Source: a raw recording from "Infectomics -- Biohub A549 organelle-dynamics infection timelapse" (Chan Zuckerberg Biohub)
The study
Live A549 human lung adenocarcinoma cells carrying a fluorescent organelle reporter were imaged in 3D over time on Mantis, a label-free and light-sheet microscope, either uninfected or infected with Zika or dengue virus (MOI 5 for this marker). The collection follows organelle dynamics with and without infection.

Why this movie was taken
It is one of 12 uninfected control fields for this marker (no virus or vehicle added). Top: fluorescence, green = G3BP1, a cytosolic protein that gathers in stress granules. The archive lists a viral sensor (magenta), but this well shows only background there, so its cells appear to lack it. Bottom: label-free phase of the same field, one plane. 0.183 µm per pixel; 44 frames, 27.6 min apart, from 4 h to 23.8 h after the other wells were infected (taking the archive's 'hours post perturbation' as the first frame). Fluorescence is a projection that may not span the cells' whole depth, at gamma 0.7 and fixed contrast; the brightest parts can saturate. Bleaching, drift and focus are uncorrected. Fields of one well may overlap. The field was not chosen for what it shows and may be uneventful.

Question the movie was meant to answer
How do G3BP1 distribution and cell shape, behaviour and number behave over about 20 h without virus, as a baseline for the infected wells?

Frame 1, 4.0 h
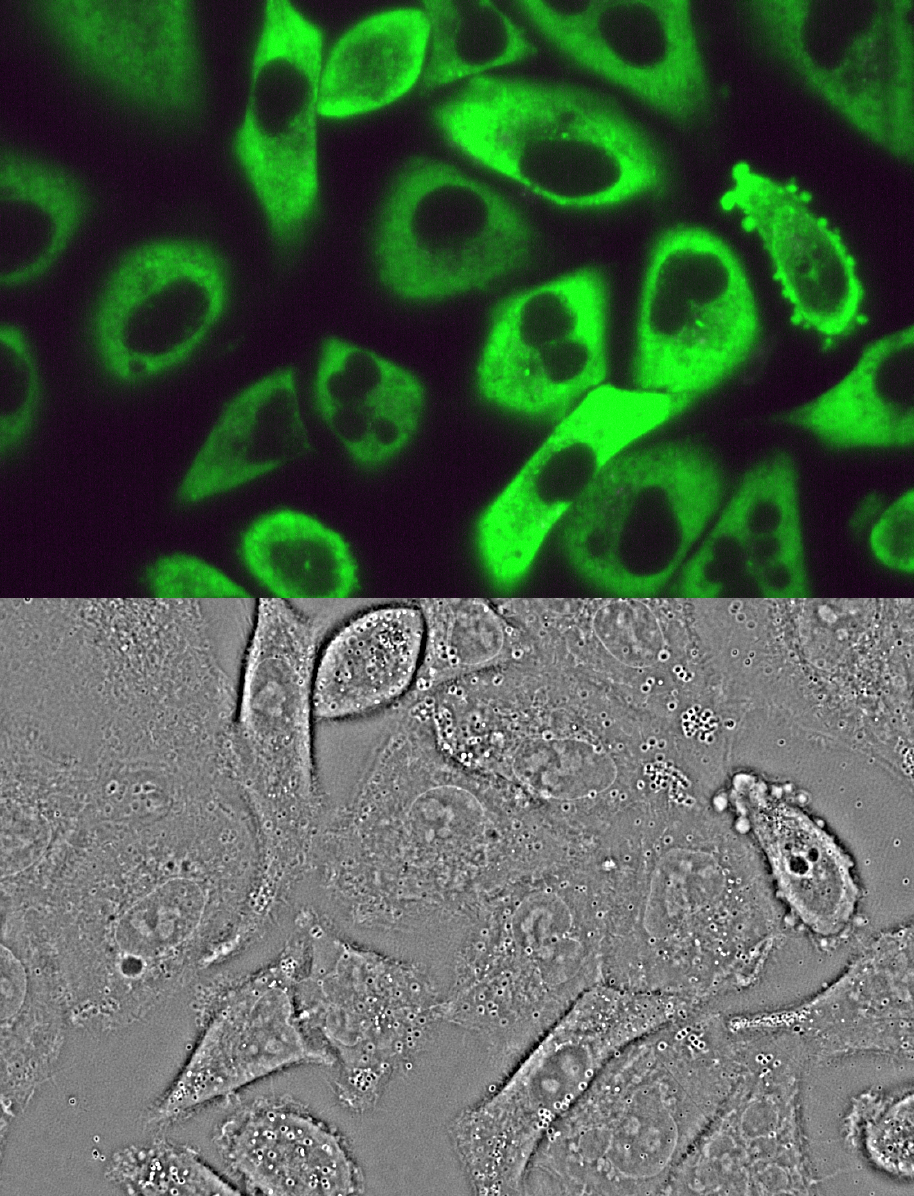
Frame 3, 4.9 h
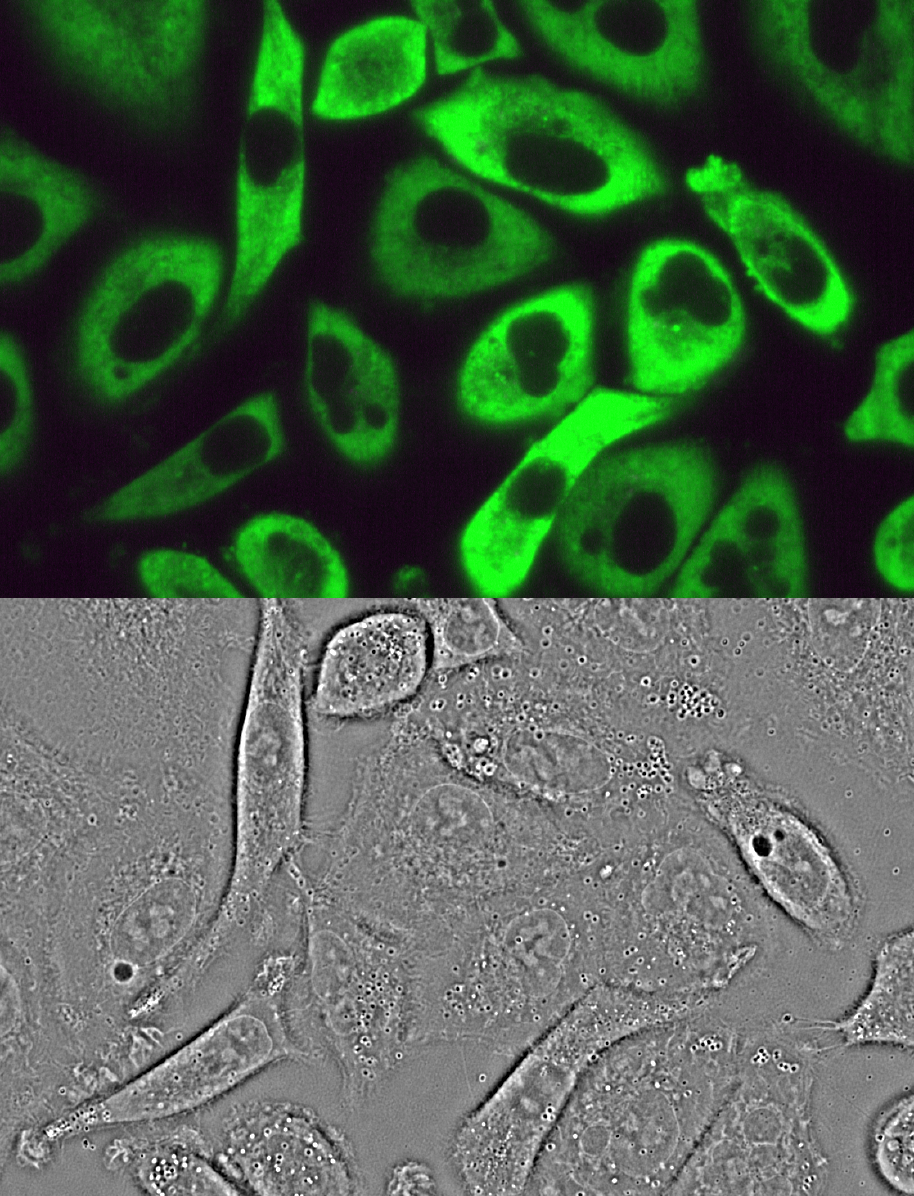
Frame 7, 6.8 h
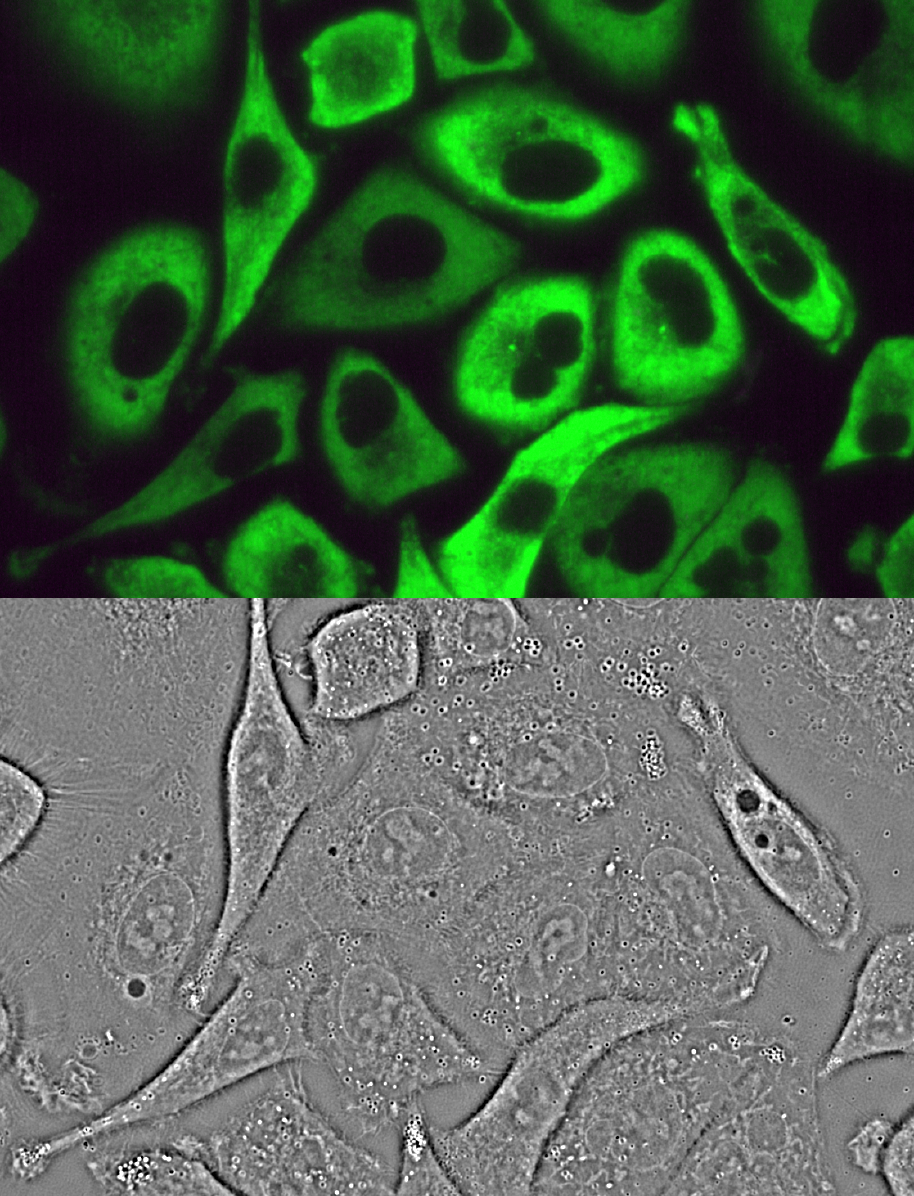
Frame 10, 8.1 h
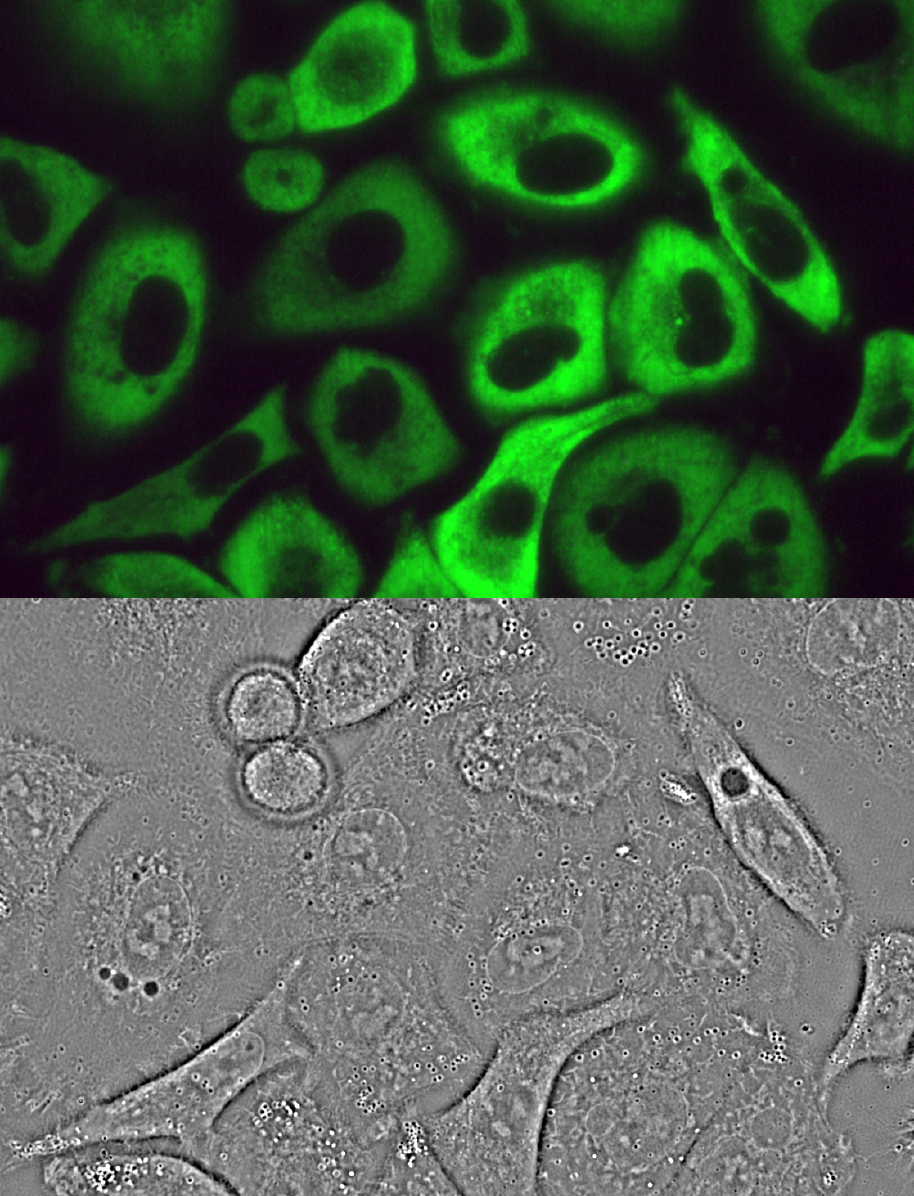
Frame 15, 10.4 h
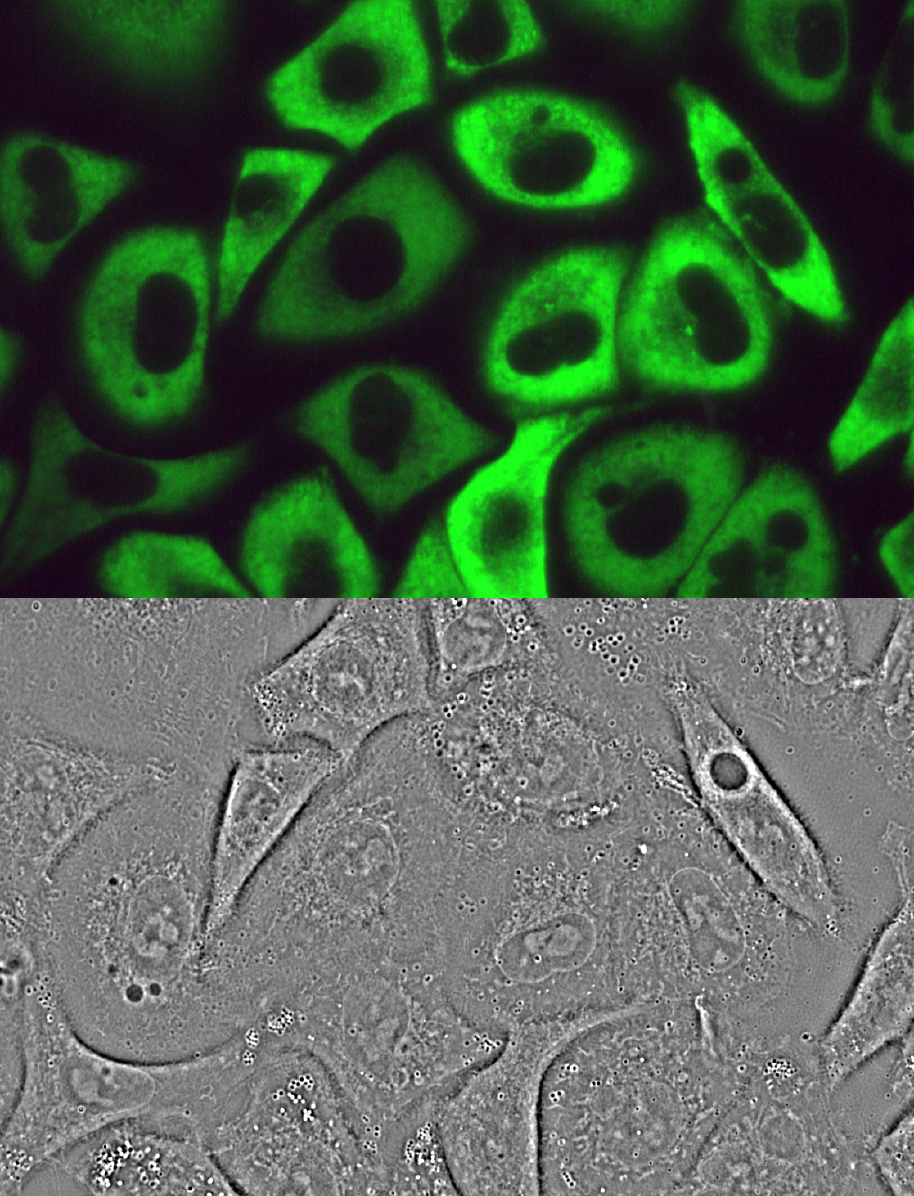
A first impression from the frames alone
Solitary long-lived G3BP1 focus beside the nucleus, possibly at the centrosome and possibly linked to the hours after division. Seen: two neighbouring cells each hold one or two points of G3BP1 beside the nucleus. In the notched cell the focus stays at the concave side from 4.0 h to about 11 h, sometimes as a close pair, then fades. A similar single point appears beside the nucleus in a daughter of the upper bright cell at about 19.2-19.7 h, roughly 5-6 h after its birth. Known: stress granules usually form in numbers and dissolve within hours of stress relief, so a solitary focus lasting many hours behaves differently. Inference: position, number and pairing fit a centrosome-associated pool or a small aggregate kept there. The two neighbours have similar brightness and lobed nuclei and neither divides in 20 h, so they could be recently born sisters, which would make the focus a feature of early interphase. If so, it is a false positive to exclude when counting virus-induced granules.

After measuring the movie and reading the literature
Lone G3BP1 spot parked beside the nucleus
In a few uninfected lung cancer cells (6-7 of at least 40-53 followed), one tiny spot of the stress-granule protein G3BP1 stays beside the nucleus for hours and is not confined to newly divided cells; whether it sits on the centrosome is untested.

The identity of this spot cannot be settled here: no centrosome marker, depth stack or tag-only line exists, and the one indirect test went against a centrosome. None of 4 mitotic cells showed a pole-like spot (contrast at most 0.27).

What is seen is solid but uncommon. G3BP1 is normally spread through the cytoplasm. In 6 or 7 cells, out of at least 40-53 in four uninfected fields, one small G3BP1 point stays in a place beside the nucleus for at least 8 detections; shuffling the frames predicts almost no such tracks. In the notched cell it is the strongest cytoplasmic peak in 17 of 17 frames, 4.0-11.4 h, and about 1 µm across. It then fades, or leaves the projected depth. In the left neighbour it is present in 27 of 40 measurable frames up to about 22 h, with a gap at frames 18-23. It lies in the G3BP1-poor organelle zone, which other texture peaks do not favour, and is sometimes a rod or close pair. It recurs in 2 of 3 further control fields, including another well, and in one Zika field before scattered granules appear. One control field has none. Infected fields later show many scattered granules per cell, a different pattern.

The proposed link to the hours after division fails in the cells that can be timed. A cell in the second field carries the focus in most frames from 8 to 28 and reaches metaphase at frame 36, about 3.7 h after last sight. The left cell shows it over about 18 h without dividing. The upper cell gives a weaker case before its own mitosis; its 7 detections are within reach of chance. The cited daughter focus is clear in one frame only, and no daughter of the four divisions followed gave a lasting focus.

The best reading, inferred from position alone, is a small G3BP1-containing body at or near the interphase centrosome (about 45%). A perinuclear aggregate of the tagged protein (22%), an autofluorescent vesicle (13%) and a nuclear fold or projection overlap (12%) remain. Against the centrosome are the 4 mitoses, the many cells without a focus, and the fading.

The nearest paper opened, PMC3179929, places GW/P bodies at the centrosome through interphase. What is left as new is only the lone G3BP1 focus in some unstressed A549 cells; the search was limited, and the record is silent. Practical use: treat lone perinuclear foci as baseline when counting virus-induced granules. Pericentrin co-imaging and a tag-only line would decide.

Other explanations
1. Small perinuclear aggregate of the tagged protein, about 22%. For: single, persistent, in a minority of cells, absent at spindle poles. Against: no steady growth over frames 2-16. Untested: tag-only line.
2. Autofluorescent lysosome or other vesicle, about 13%. For: same zone, one colour. Against: phase shows many vesicles while one or two points glow, and none clearly matches (one plane; weak).
3. Cytoplasm in a nuclear fold or tunnel, or overlap made by the projection, about 12%. For: points inside nuclei do occur (left cell; late B_4 tracks), and some foci hug the nuclear edge. Against: main foci usually stand clear of the nucleus by 1-4 µm.
4. Ordinary stress granule, about 7%. Against: single, fixed place, hours long; infected fields show many scattered granules.
5. Noise or fixed pixel pattern, about 1%: it moves with the cell, and long tracks vanish on shuffling.
Data handling: the projection could hide foci outside its depth, make a focus seem to fade, or place an object above or below the nucleus beside it. Gamma was inverted before measuring; excess over background uses unsaturated spots only as far as the 8-bit display allows. The movie was not averaged or spliced as far as tested.

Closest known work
Nearest opened: PMC3179929 (passages). Two GW/P bodies (GW182, Ago2) sit at the centrosome or basal body through interphase in astrocytes and synoviocytes, citing earlier live U2OS work. Same: one or two RNA-granule-type foci at the cell centre in interphase. Differs: P-body proteins with centrosome co-staining, not G3BP1, not A549. Left as new: a lone long-lived G3BP1 focus in some unstressed A549 cells, without proof of centrosome identity.
PMC8976915 (passages opened): G3BP1 foci in uninfected cells, but many small ones, induced by medium from infected cells.
PMC6627235 (opened by term search, no match): centriolar satellite proteome.
PMC7348975 (passages opened): satellite interactome touches P-bodies; no G3BP passage.
PMC9033585 (not opened; abstract): aggresomes assemble at the centrosome; supports rival 1.
PMC12978184 (not opened; abstract): A549 G3BP1-GFP knock-in live imaging after a chemical; nearest cell system.
PMC7019544 (not opened; opening text): Sindbis capsids and SG factors at a single site; viral.

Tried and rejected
- A loose spot detector gave hundreds of hits per frame from texture and edges; replaced by the strict one. Positive control for the strict one: up to 223 detections per frame in Dengue and 93 in Zika, against 0-10 in controls.
- A check returned nothing and is not used.
- The background-percentile test in a check is biased towards dim zones; a check compares with other peaks.
- Tracks of 4-7 detections are no longer used as evidence alone (shuffle test).
- Phase matching of the focus was inconclusive.
- The automatic nucleus count is an undercount.
- Scoring all 12 control fields by time since division was not possible (4 opened, including main).

